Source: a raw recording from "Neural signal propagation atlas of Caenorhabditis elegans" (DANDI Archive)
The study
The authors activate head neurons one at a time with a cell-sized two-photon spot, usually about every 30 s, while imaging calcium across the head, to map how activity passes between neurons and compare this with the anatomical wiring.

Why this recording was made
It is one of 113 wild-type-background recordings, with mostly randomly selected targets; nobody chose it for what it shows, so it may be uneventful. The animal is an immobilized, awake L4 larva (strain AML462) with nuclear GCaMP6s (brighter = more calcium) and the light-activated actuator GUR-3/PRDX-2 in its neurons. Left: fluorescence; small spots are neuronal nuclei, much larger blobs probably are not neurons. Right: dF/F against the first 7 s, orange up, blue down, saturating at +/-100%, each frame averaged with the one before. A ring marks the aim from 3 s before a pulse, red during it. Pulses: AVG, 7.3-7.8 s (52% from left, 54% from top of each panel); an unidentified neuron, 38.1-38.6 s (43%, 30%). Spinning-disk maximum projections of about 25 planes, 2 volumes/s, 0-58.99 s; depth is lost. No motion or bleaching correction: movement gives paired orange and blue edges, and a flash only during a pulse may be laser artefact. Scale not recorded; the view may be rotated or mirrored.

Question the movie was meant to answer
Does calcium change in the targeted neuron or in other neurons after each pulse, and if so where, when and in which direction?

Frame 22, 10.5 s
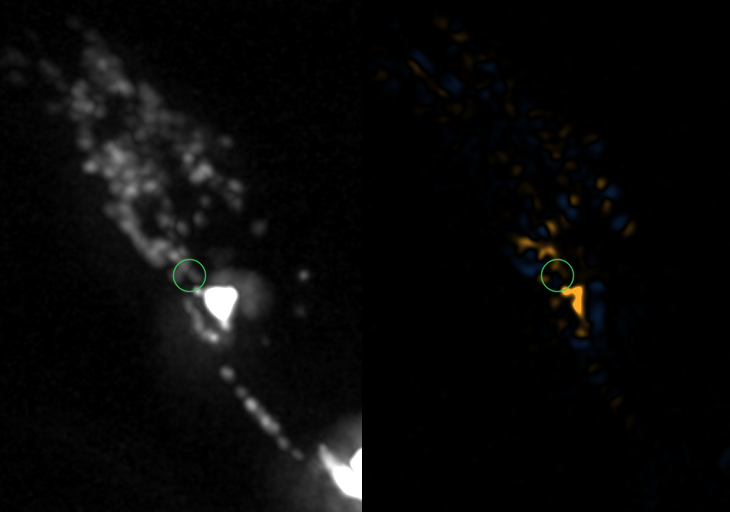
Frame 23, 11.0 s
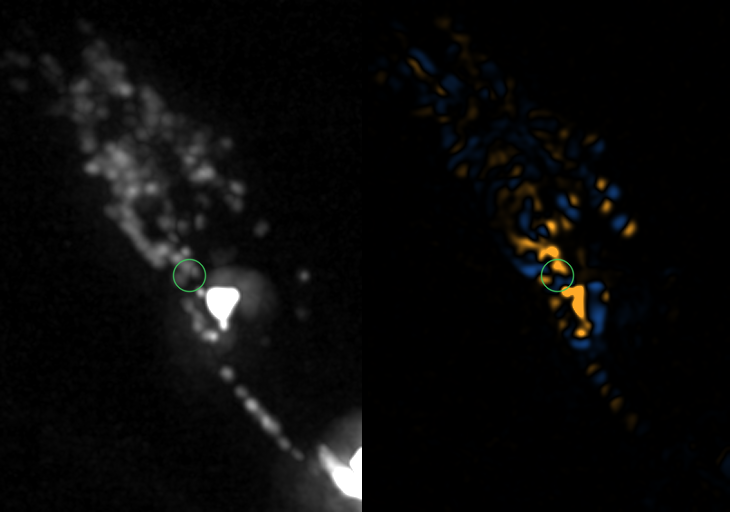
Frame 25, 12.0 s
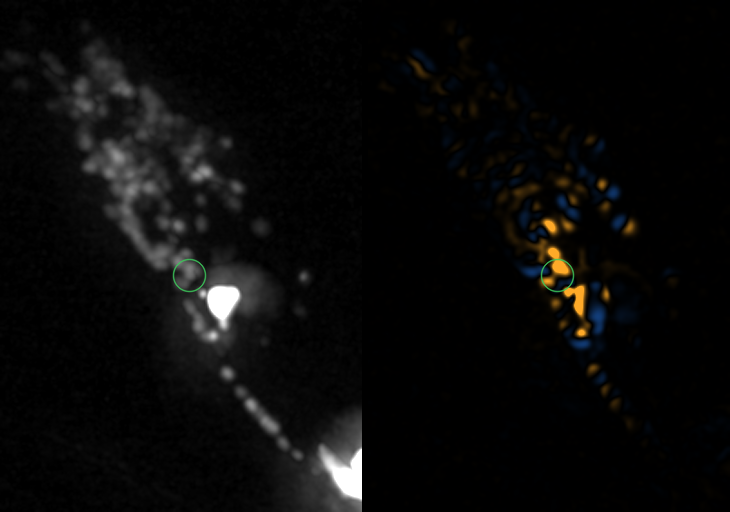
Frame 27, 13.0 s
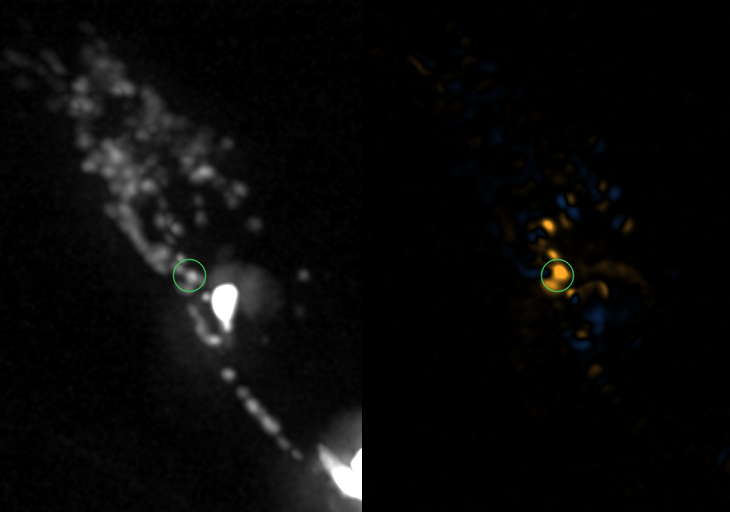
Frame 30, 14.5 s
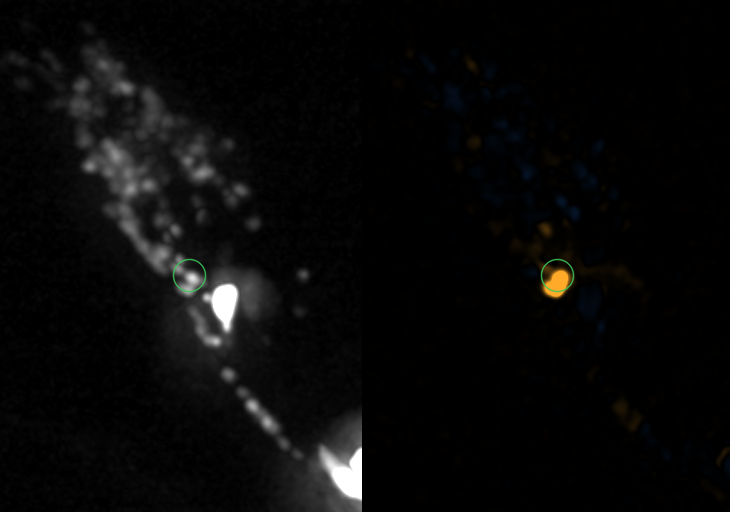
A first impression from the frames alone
A half-second pulse is followed by a delayed calcium plateau lasting more than ten seconds in two touching nuclei. Seen: the pulse ends at 7.8 s, the gain climbs clearly from about 11 s, saturates by 14.5 s, and is held in both nuclei until about 28 s before falling. They rise together but decay differently: the posterior one returns to baseline by about 50 s while the inner one stays raised. Inference: the plateau far outlasts the light, so it could reflect a self-sustained depolarised state, slow GUR-3/PRDX-2 signalling, slow nuclear calcium clearance, or a spontaneous event. The joint rise would fit coupling, shared input or off-target light; the split decay argues for two cells rather than one.

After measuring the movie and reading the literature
Light-hit worm neuron answers late and long
In one pulse in one worm, half a second of laser light on a neuron was followed about four to six seconds later by a calcium rise lasting more than twenty seconds in that cell and a spot beside it; targeted neurons in other worms often answer in a similarly slow way, so this probably reflects the method more than this cell, although the cause was not tested.

What cannot be tested comes first: there is one AVG pulse in one worm, with no sham pulse, actuator-free animal, raw 3D stack or mutant. The cause of this event is therefore inferred.

What is seen is solid. After a 0.5 s pulse, the aimed nucleus rose from 44 counts to more than four times that, stayed flat from about 14.5 to 27 s, and was still more than twice baseline at the end. It was not clipped. None of 47 other nuclei in the movie changed as much (3.33 against a maximum of 0.39). Laser glow was confined to the pulse frame.

Two corrections matter. The partner that rises with the target is a dim spot on its flank (half-rise 13.5-14 s against 13.0 s), which returns to baseline. The inner nucleus that stays bright rises separately, at 24 s. This holds for five fitted spot widths. The saturated change panel merged these into one pair. Also, a twitch from about 10.3 to 12.5 s hides the onset, so the delay is only roughly 4 to 6 s.

Could processing have produced it? Not the plateau: it is in the plain fluorescence panel, and two-frame averaging cannot make a 20 s response. Depth projection could have placed cells at different depths side by side, so whether flank and target touch, or whether the flank is a separate nucleus at all, stays open. The clip's end truncates the inner cell's decay.

Is it special to AVG? Probably not. The aim beat every sham nucleus for 6 of 11 marked pulses and the 95th percentile for 10 of 11, RIMR being the exception; AVEL's site changed as much at an earlier pulse, so it does not count. Three other targets, CEPDR and two unidentified cells, gave clean responses that were both slow (half-rise 4.4-5.9 s) and long (15.5-22 s above half, two truncated). AWBL was faster. Named targets may be biased to responders, since the authors kept only pulses with a response.

A slow actuator and nuclear calcium readout explain most of this; the strain's authors call the actuator's mechanism unknown. AVG's own light receptor LITE-1 and a self-sustained state cannot be excluded. The flank spot could be coupled, co-driven or grazed by light. The late nucleus may be spontaneous: another cell, C2, also rises near 24 s.

The nearest opened paper, TWISP (PMC11228852), already shows a target and other cells responding together. What is left as new is one trial's time courses. Verdict: a real, probably ordinary autoresponse, with an unproven local recruitment.

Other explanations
Not mutually exclusive.
1) Self-sustained state of AVG contributes: about 20%. For: about 13 s flat top outlasting the light. Against: gradual decay and long responses at 3 unrelated targets. Indicator saturation could also flatten the top. No voltage data.
2) Why F rises with P: coupling, synaptic drive or shared input about 45%; off-target light about 35%; not a separate nucleus (blur, projection or fit artefact) about 20%. F decays faster and improves the fit by 18-30% at all widths, which favours a second source. At 2 volumes/s coupling and light cannot be separated.
3) I is downstream or spontaneous: about equally likely; direct light unlikely given the 11 s lag.
4) Spontaneous coincidence for P: about 8%. Sham places and times argue against, but one trial and no sham pulse cannot exclude it.
5) Motion or focus: below 3% for the plateau (similar twitches near 16, 29, 43 s last a frame or so), but it does obscure onset.
6) Laser artefact: below 1%; flash is in frame 16 only.

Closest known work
Nearest opened: PMC11228852, TWISP. Same: strain, two-photon stimulation, target plus other cells responding (AIYL stimulated; AIYL, AIMR, AIML respond). Differs: other neurons; no plateau or duration discussed in the passages read; it says GUR-3 transients have rise and fall times like those to odour. Left as new: only the single-trial time courses of P, F and I near AVG.
PMC10632145 (opened, passages): same dataset; autoresponses expected; no AVG passage found.
PMC12135013 (opened, passages): AVG is activated by blue light through its own LITE-1; lighting only the soma gave a minimal, non-significant neurite response. Differs: one-photon light, jRCaMP, no neighbours.
PMC9521893 (opened, passages): GUR-3/PRDX-2 light and peroxide responses in I2/PHA; no durations found in the passages read.
PMC4408612: tried, not available. PMC10980225: search result only, modelling that mentions bistable responses, not AVG.

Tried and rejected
Clipping: none. Bleaching or global brightening: not seen. Motion as source of plateau: rejected; as mask of onset: kept. One split nucleus: disfavoured; P and I have half-rises 11 s apart at all widths, but F is not excluded without the 3D stack. P and I rising together: rejected.
WEAKENED: my earlier count of 4 of 56 spots with steep rises, all after pulses, is not independent evidence. Three are one cluster around the second target, the list missed I and catches only fast rises, and of 10 spots at a lower threshold one is outside the pulse windows and several at 12-13 s are probably twitch displacement. The sham-nucleus test replaces it.
WITHDRAWN: '4-5 of 5 other movies' as repeats. AVER, AVEL, RIR and RIMR peaks lay 18-20 px from the aim; OLQVR's position was my guess and gave nothing usable.
Failed script: a check. Searches on AVG plateau, bistability, AVG coupling and GUR-3 kinetics found no direct match.

